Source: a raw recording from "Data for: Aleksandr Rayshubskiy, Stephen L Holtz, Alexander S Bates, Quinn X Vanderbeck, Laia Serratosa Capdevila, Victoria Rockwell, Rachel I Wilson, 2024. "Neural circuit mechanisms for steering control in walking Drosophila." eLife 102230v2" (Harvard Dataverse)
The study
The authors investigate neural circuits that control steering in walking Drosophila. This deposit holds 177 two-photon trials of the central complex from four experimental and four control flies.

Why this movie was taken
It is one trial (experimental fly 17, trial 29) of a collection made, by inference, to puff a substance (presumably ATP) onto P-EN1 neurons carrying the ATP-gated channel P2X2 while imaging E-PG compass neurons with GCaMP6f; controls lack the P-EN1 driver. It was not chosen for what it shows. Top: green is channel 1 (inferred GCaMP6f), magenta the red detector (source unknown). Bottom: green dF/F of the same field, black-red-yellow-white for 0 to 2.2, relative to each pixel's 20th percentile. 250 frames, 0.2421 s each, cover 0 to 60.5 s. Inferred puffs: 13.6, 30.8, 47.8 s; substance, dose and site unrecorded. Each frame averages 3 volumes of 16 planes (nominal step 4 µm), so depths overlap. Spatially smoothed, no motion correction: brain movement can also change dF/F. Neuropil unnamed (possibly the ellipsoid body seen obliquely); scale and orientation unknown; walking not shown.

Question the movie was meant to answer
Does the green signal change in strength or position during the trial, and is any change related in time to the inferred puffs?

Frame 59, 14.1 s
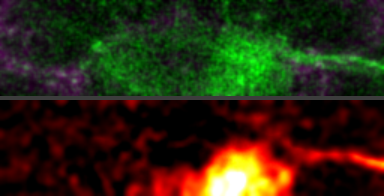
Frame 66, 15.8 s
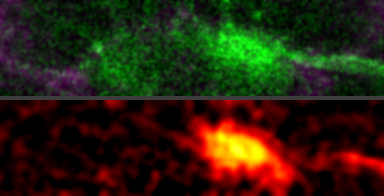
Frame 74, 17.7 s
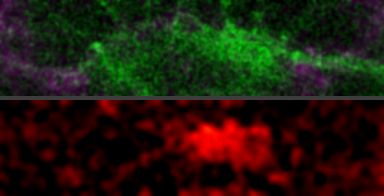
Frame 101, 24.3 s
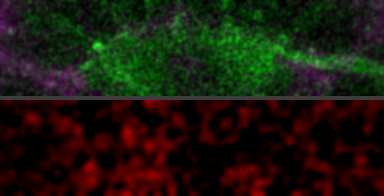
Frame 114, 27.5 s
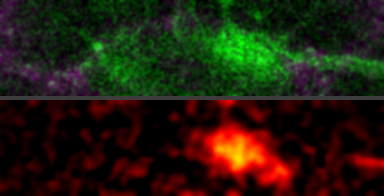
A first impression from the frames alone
Each puff displaces E-PG activity into the same deep sector, then activity returns to the shoulder. Seen: after all three inferred puffs (13.6, 30.8, 47.8 s), intense calcium appears deep in the limb within about 0.5 s (14.1, 31.3, 48.4 s) and later gives way to the shoulder (15.8, 34.5, about 49.6 s). Spontaneous bursts of nearly equal strength stay at the shoulder (38.6, 42.8, 56.9 s). Established: P-EN activity can excite E-PG cells and move the bump. Inference: the return could be a compensatory turn restoring a preferred heading, re-anchoring by sensory cues, or relaxation to a network bias. These make different predictions, and walking is not shown.

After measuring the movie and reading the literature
Puffs jump the fly compass to one place
In this trial each of three puffs makes activity in a fly's internal compass appear at the same place and then move away over one to four seconds, an effect the original study set out to produce and already describes.

In a walking fly, E-PG cells carry one patch of activity, the bump, that turns around the ellipsoid body as the fly turns. The first reader saw that each puff places activity in the same deep sector of one limb and that it later moves to the shoulder. This is real in 3 of 3 puffs. The sector is quiet before each puff, rises within two frames and peaks at 2.4-3.1 dF/F; elsewhere it stays below 0.45. With regions drawn from the other puffs, no puff-free frame matches (0 of 168).

It repeats in 13 of 13 puffs in three other movies of flies with the P-EN1 driver; with this trial, 16 of 16 puffs, four movies, three flies.

The control must be stated plainly. I first called it silent; it is not. In the one driverless puffed movie, the first 5 of 9 puffs are followed by a small deep rise (0.18-0.34) and the last 4 by none. The rise is several times smaller than most experimental responses and inconsistent in place, but a minor effect without the driver remains possible. That P-EN1 cells are the main cause therefore rests mostly on the paper's four control flies.

'Displaces' and 'returns' are less secure. The shoulder was not visibly active before the puffs. A faint signal at the arch top fell after each puff, but only 1 of 3 falls survives a held-out test. The later move to a shoulder occurs in 3 of 3 puffs here and 6 of 13 elsewhere. The paper reports compensatory turning with bump return in 40% of trials, the likeliest account, but walking is not shown. Decay of the driven activity, or habitual turning, would look alike. Puff-free drift matches the return's direction in 5 of 8 episodes and opposes it in 3, so it decides nothing.

Could the processing produce this? Averaging three volumes blurs timing to 0.24 s. Collapsing depth can merge sectors, and the lower ellipsoid body is cut off, so 'deep' may be only the visible edge of the response. The 20th-percentile baseline makes the dim deep part look stronger: in raw green it is about equal to puff-free shoulder bursts. None of these creates signals locked to 16 puffs. Axial movement was not measured.

The finding is not new. The source paper says the bump tended to jump to the same location in every trial, rarely did so in controls, and often returned; it credits Green et al. 2019, which I could not open. Nothing of substance is left as new.

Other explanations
1. Decay of the driven activity with the network's own bump re-emerging: about 30%. For: in puff 2 deep falls from 2.98 to about 0.5 before the shoulder rises. Against: puffs 1 and 3 slide through the lateral part.
2. Habitual turning or sensory re-anchoring: about 20%. For: 5 of 8 puff-free episodes drift the same way. Against: 3 of 8 drift the other way (-2.9, -10.1, -3.5 deg/s), and the shoulder lags the lateral part by more than one frame in only 3 of 8 puff-free bursts (0.40, 0.45, 0.49 s), by under a frame in 3, and not in 2.
3. Effect not needing the P-EN1 driver as main cause: about 7%. For: the small control rise. Against: it is smaller and inconsistent in place, absent in the last 4 puffs, and rare in the paper's controls.
4. Brain movement or focus: about 2%. Against: no shift at puffs; left limb and background unchanged within 0.03. Axial motion untested.
5. Dye: about 1%.

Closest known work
PMC12279373 (opened; the source and nearest): same manipulation; same-site jump and return stated. Differs only in pooling trials and aligning to walking; nothing of substance is left as new.
Green et al. 2019 (not opened, not found in the search; known through its citation): procedure and jump plus compensatory turn.
PMC5440168 (passages opened): P-EN activation excites E-PG cells, recorded in the gall, and the anatomical offset; no puff and return in the passages read.
PMC10881397 (passages opened): P2X2/ATP in the bridge, but PFL2 cells.
PMC10881393 (passages opened): corrective turns after visual jumps.

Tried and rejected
- Movement: shifts at most 0.7 px. Dye: a check. Saturation: a check.
- Region chosen after seeing the response: jump survives held-out regions, 16 of 16; arch drop does not (1 of 3).
- 'Control silent': my first reading, withdrawn. Control bump position changes by 3.5-9 px in x over its last 4 puffs with no common site; its left-limb signal fell 0.88 after 37.9 s.
- 'Puff-free bursts all sweep the same way': withdrawn; 5 of 8.
- Shoulder as pre-puff site: not supported here, but it was in fly 23 trial 14 (0.28-0.90) and before puff 52.5 s of fly 22 trial 7 (1.84).
- Fly 23 trial 24, no puff: deep at most 0.51, noise.
- Not testable: walking, axial motion, more controls (5-movie limit used).

